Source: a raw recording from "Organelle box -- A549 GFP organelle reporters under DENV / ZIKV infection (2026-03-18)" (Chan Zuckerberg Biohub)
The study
Live A549 human lung adenocarcinoma cells, each well carrying one GFP-tagged organelle marker, were imaged in 3D every 6 hours on a spinning-disk confocal, with dengue virus, with Zika virus, or uninfected (two control wells).

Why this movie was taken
It is one of 9 fields from the dengue well (C1) with the MAP4 marker, part of a systematic collection pairing organelle reporters with label-free images; it was not chosen for what it shows. Left: GFP-tagged MAP4, marking microtubules, as a maximum projection that may not span the whole cell depth (gamma 0.7, brightest parts can saturate). Right: label-free phase of the same field, one plane, reconstructed from brightfield. Four frames, at 0, 6, 12 and 18 h after the first frame; filming began a few hours after virus was added, and the dose is not given. 0.353 µm per pixel. No channel reports which cells are infected, and the predicted nucleus and membrane channels are not shown. Cells can move, divide or detach unseen between frames. Bleaching, drift and focus are uncorrected, and fields of one well may overlap.

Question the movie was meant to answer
Do the microtubule marker, cell shape and cell number change over 18 h in a dengue-exposed well, and how does this compare with the Zika and uninfected wells?

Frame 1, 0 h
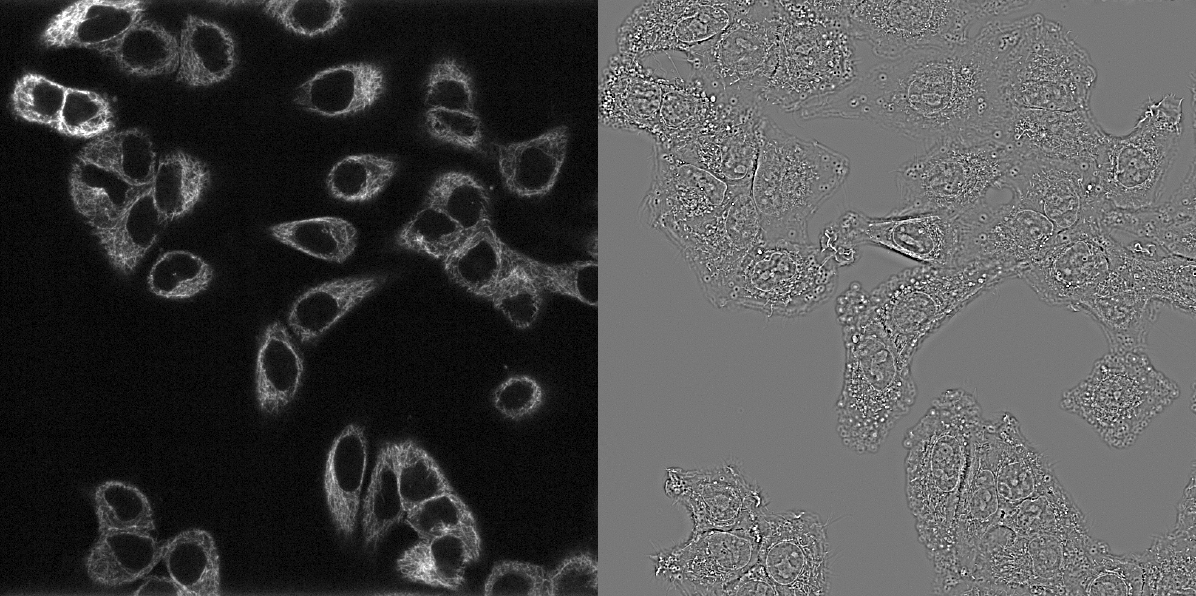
These A549 cells, a lung epithelial tumour line, are in interphase, and their microtubules form a scaffold that positions organelles and carries cargo by dynein and kinesin. MAP4 binds along the microtubule lattice and stabilises it, so the GFP tag reports polymer together with how much MAP4 each cell makes. Fine filaments wrap each dark nucleus, which excludes MAP4, and in many cells they gather more densely on one side, probably where the centrosome and Golgi lie. One adjoining pair is much brighter than its neighbours, more likely through higher expression or thicker, rounder cell bodies than through a viral effect.

In phase, the cells form adherent islands with open substrate between them, and their thin margins spread well beyond the MAP4 signal. The isolated cell shows only a perinuclear ring inside a broad body, so the projection probably misses the flat basal layer, and the dark margins cannot be read as microtubule loss. I see no clear mitotic spindle.

Dengue is known to enter by endocytosis, ride microtubules inward and replicate on ER membranes near the nucleus. A few hours after exposure, little remodelling would be expected, and no collapse or widespread rounding is evident. This is the reference state, with infection of any given cell unknown.

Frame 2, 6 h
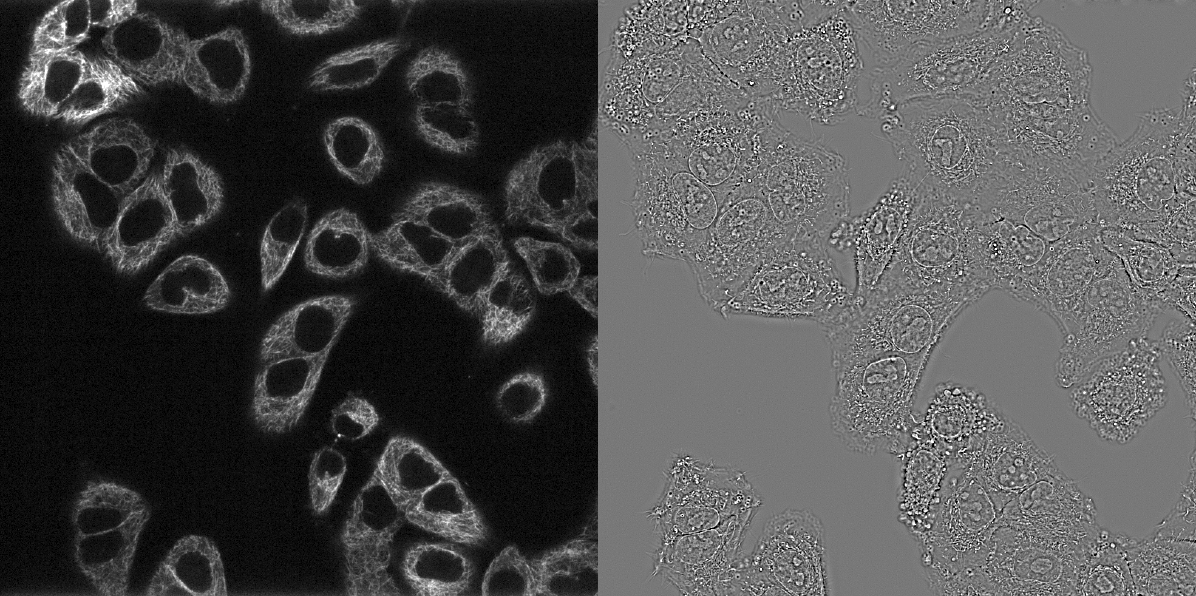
At least one A549 cell has probably just divided, so the cell cycle is still running in this dengue-exposed well. Where a single elongated cell lay at the edge of the lower island, two small, compact cells now face each other, with a bright MAP4 spot between them. That spot is most likely the midbody, the bundled spindle remnant that persists until abscission. Both cells look rounded and granular in phase, as daughters that have not fully respread would.

Elsewhere the interphase arrays have rearranged as cells shifted and changed shape, but remain filamentous, with no collapse. They look fuller, though a different focal depth could explain this. Microtubules fill a deep nuclear cleft in one cell, probably pressed in by its centrosomal array; an indented nucleus was already present at 0 h, so this is not specifically viral. Very bright neighbours persist at the upper edge, fitting heritable expression differences. Nothing here identifies infected cells.

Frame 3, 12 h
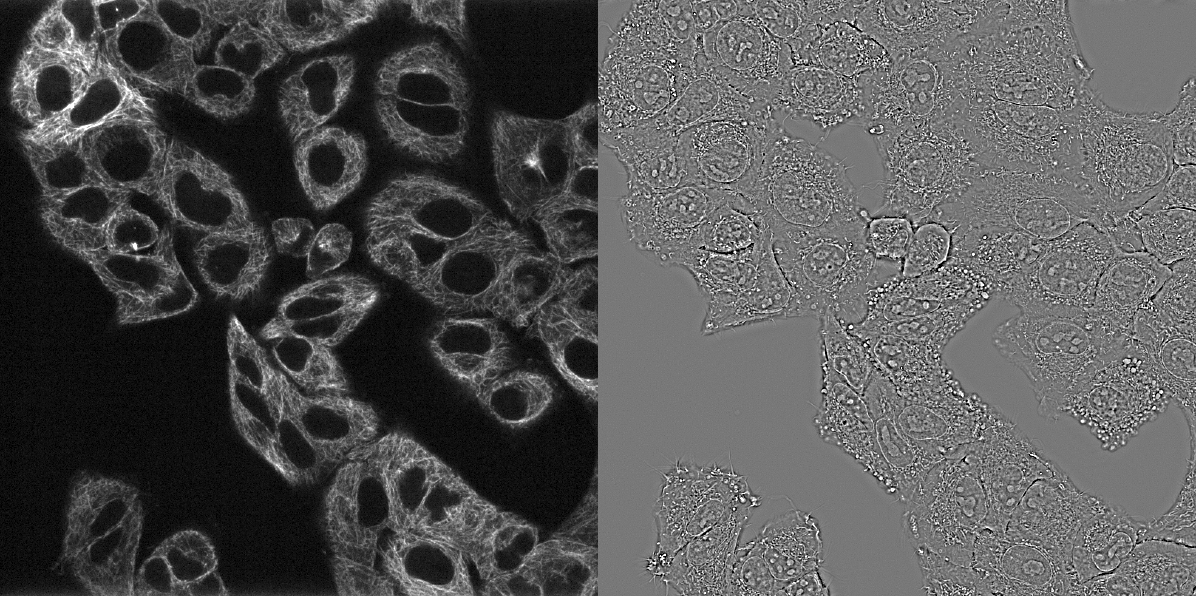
The A549 cells are still cycling 12 h into filming, with cells apparently on both sides of mitosis, so any infection here has not visibly stopped proliferation. Where the left and right parts of the sheet meet, two small, compact cells are pressed together and sharply outlined in phase. Each has microtubules converging on a bright focus, as centrosomal arrays do when they regrow after mitosis. They are most likely new daughters, perhaps of the elongated cell or its round neighbour seen there at 6 h, though the division went unseen. In the right-hand part, a flat cell is probably in late G2 or prophase. An intense MAP4 aster sits against its nucleus, the rest of its array is thin, and its nucleus looks evenly granular in phase, without the clear nucleoli of its neighbours. The 6 h pair is no longer recognisable, so its daughters have probably respread among the lower cells.

In the left island, a small round cell carries an intense MAP4 spot beside its nucleus, possibly a centrosome or midbody remnant.

Elsewhere MAP4 arrays now fill about 64% of the cell-covered area, against 45% at 6 h. Spreading or a lower focal plane could both contribute; uninfected wells make a similar step at this time, so it is not evidence of a viral effect. I see no microtubule collapse or widespread rounding; without an infection marker, this cannot show whether dengue is replicating.

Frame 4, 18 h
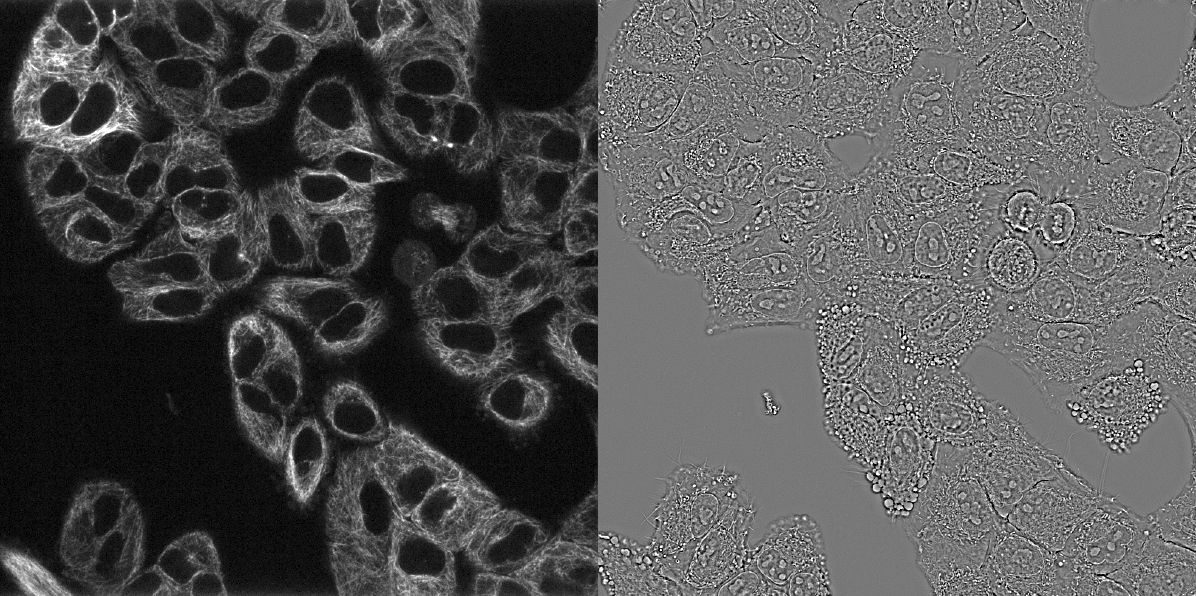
The A549 cells are still dividing 18 h into filming, and this frame catches mitosis directly. In the right-hand part of the sheet, two round cells each hold a bar of condensed chromatin in phase, with bundled MAP4 signal between them, fitting late anaphase or telophase with a central spindle. A third round cell beside them has dim, diffuse MAP4 and a few short filaments, probably early mitosis, though a dying cell is possible. Mitotic phosphorylation is known to weaken MAP4's grip on microtubules, which could explain the haze.

Other divisions have probably finished since 12 h. Nearby, two nuclei have replaced one member of a closely paired couple, with two bright MAP4 spots facing each other across a narrow gap, as the arms of a midbody do. Two flat cells with quiet interphase arrays now fill the place of the cell that carried the bright aster, probably its daughters. The compact pair is gone too, and spread cells occupy its place.

Some cells at free edges, notably in the lower bridge, now carry more and larger round phase-bright bodies. Such bodies have come and gone since the start: bridge cells bore them at 0 h and looked smoother at 6 h. Many of the outermost hold faint MAP4 signal, which favours blebs filled with cytoplasm over lipid droplets or vacuoles. Edge cells in uninfected wells carry them too, so they do not mark infection. Microtubules have not generally collapsed.

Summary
A549 cells remodel their microtubules as they spread, migrate and divide. MAP4 binds and stabilises the polymer, so the GFP signal reflects both the arrays and each cell's MAP4 level. At 0 h, interphase filaments surrounded the nuclei of cells in separate islands. By 6 h, two compact cells shared a probable midbody. At 12 h, another compact pair had microtubule foci typical of regrowth after mitosis, while a flat cell with an intense aster beside a granular nucleus was probably entering mitosis. By 18 h, two spread cells occupied that cell's place, a second pair shared a probable midbody, and two round cells with condensed chromatin and bundled MAP4 between them fitted late anaphase or telophase. A third round cell with hazy MAP4 was probably in early mitosis.

The lower-right island joined the main sheet by 6 h and the sheet became more crowded, while the lower-left group stayed apart. Dengue infection is known to depend on microtubules (PMC2825209) and replicates on ER membranes, but no frame reveals either. Most cells kept an interphase scaffold throughout.

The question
This movie answers the question partly. Visible nuclei rise from roughly 36 at 0 h to a little over 60 at 18 h, and the area covered by cells rises from about 62% to 78% of the field. Division contributes, but so may cells entering, such as the bright one at the lower-left corner at 18 h. Cells spread and pack together, with little rounding beyond probable mitosis and its aftermath. MAP4 arrays fill 37%, 45%, 64% and 63% of the cell-covered area at the four times. Fields from both uninfected wells show nearly the same course (about 34–39% to 59–61%), as do one Zika field and a second dengue field, so this is not a dengue effect; a shared focus shift or ordinary spreading could explain it. Uninfected fields also gain cells, contain mitotic cells and carry round edge bodies. The Zika field differs in showing several shrunken, blebbing, probably dying cells and large clear spaces at 18 h, which this dengue field lacks. With one field per well examined for most conditions and no infection marker, no dengue-specific change is established, and an effect in a minority of cells cannot be excluded.

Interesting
1. The isolated cell on the right appears to be the same one throughout, touching the sheet from 6 h. Its margin already bore small round bodies at 0 and 6 h, blurred by focus; they are larger and more prominent at 12 and 18 h, while it keeps perinuclear microtubules. Faint MAP4 signal in many of the outermost favours cytoplasm-filled blebs. The size increase is fairly clear; its cause is unknown, and uninfected edge cells have such bodies too. A membrane dye with frequent imaging, plus dengue NS3 or dsRNA staining, would test this.

2. Many nuclei are notched, or sit in close pairs, notably at 12 and 18 h. Centrosomal microtubules may indent nuclei. Phase shows a dark boundary between some paired nuclei, and one member of a pair was apparently replaced by two daughters by 18 h while its partner stayed in interphase, so at least some pairs are separate cells. Notching is clear; true binucleation is unproven. Nuclear, membrane and centrosome markers, with brief nocodazole treatment, would separate these.

3. The bright upper-left pair remains recognisable as a bright pair at all four times, at about 1.9 times the mean MAP4 signal of the other cells, so high expression is stable over 18 h. A bright cell above it at 0 h is followed by two bright neighbours at 6 h, which would fit inheritance through division, but it lies at the field edge and lineage is not continuous. Extra MAP4 may stabilise microtubules and alter mitosis. Frequent imaging of sorted high and low expressors, with nocodazole resistance and mitotic duration measured, would test it.

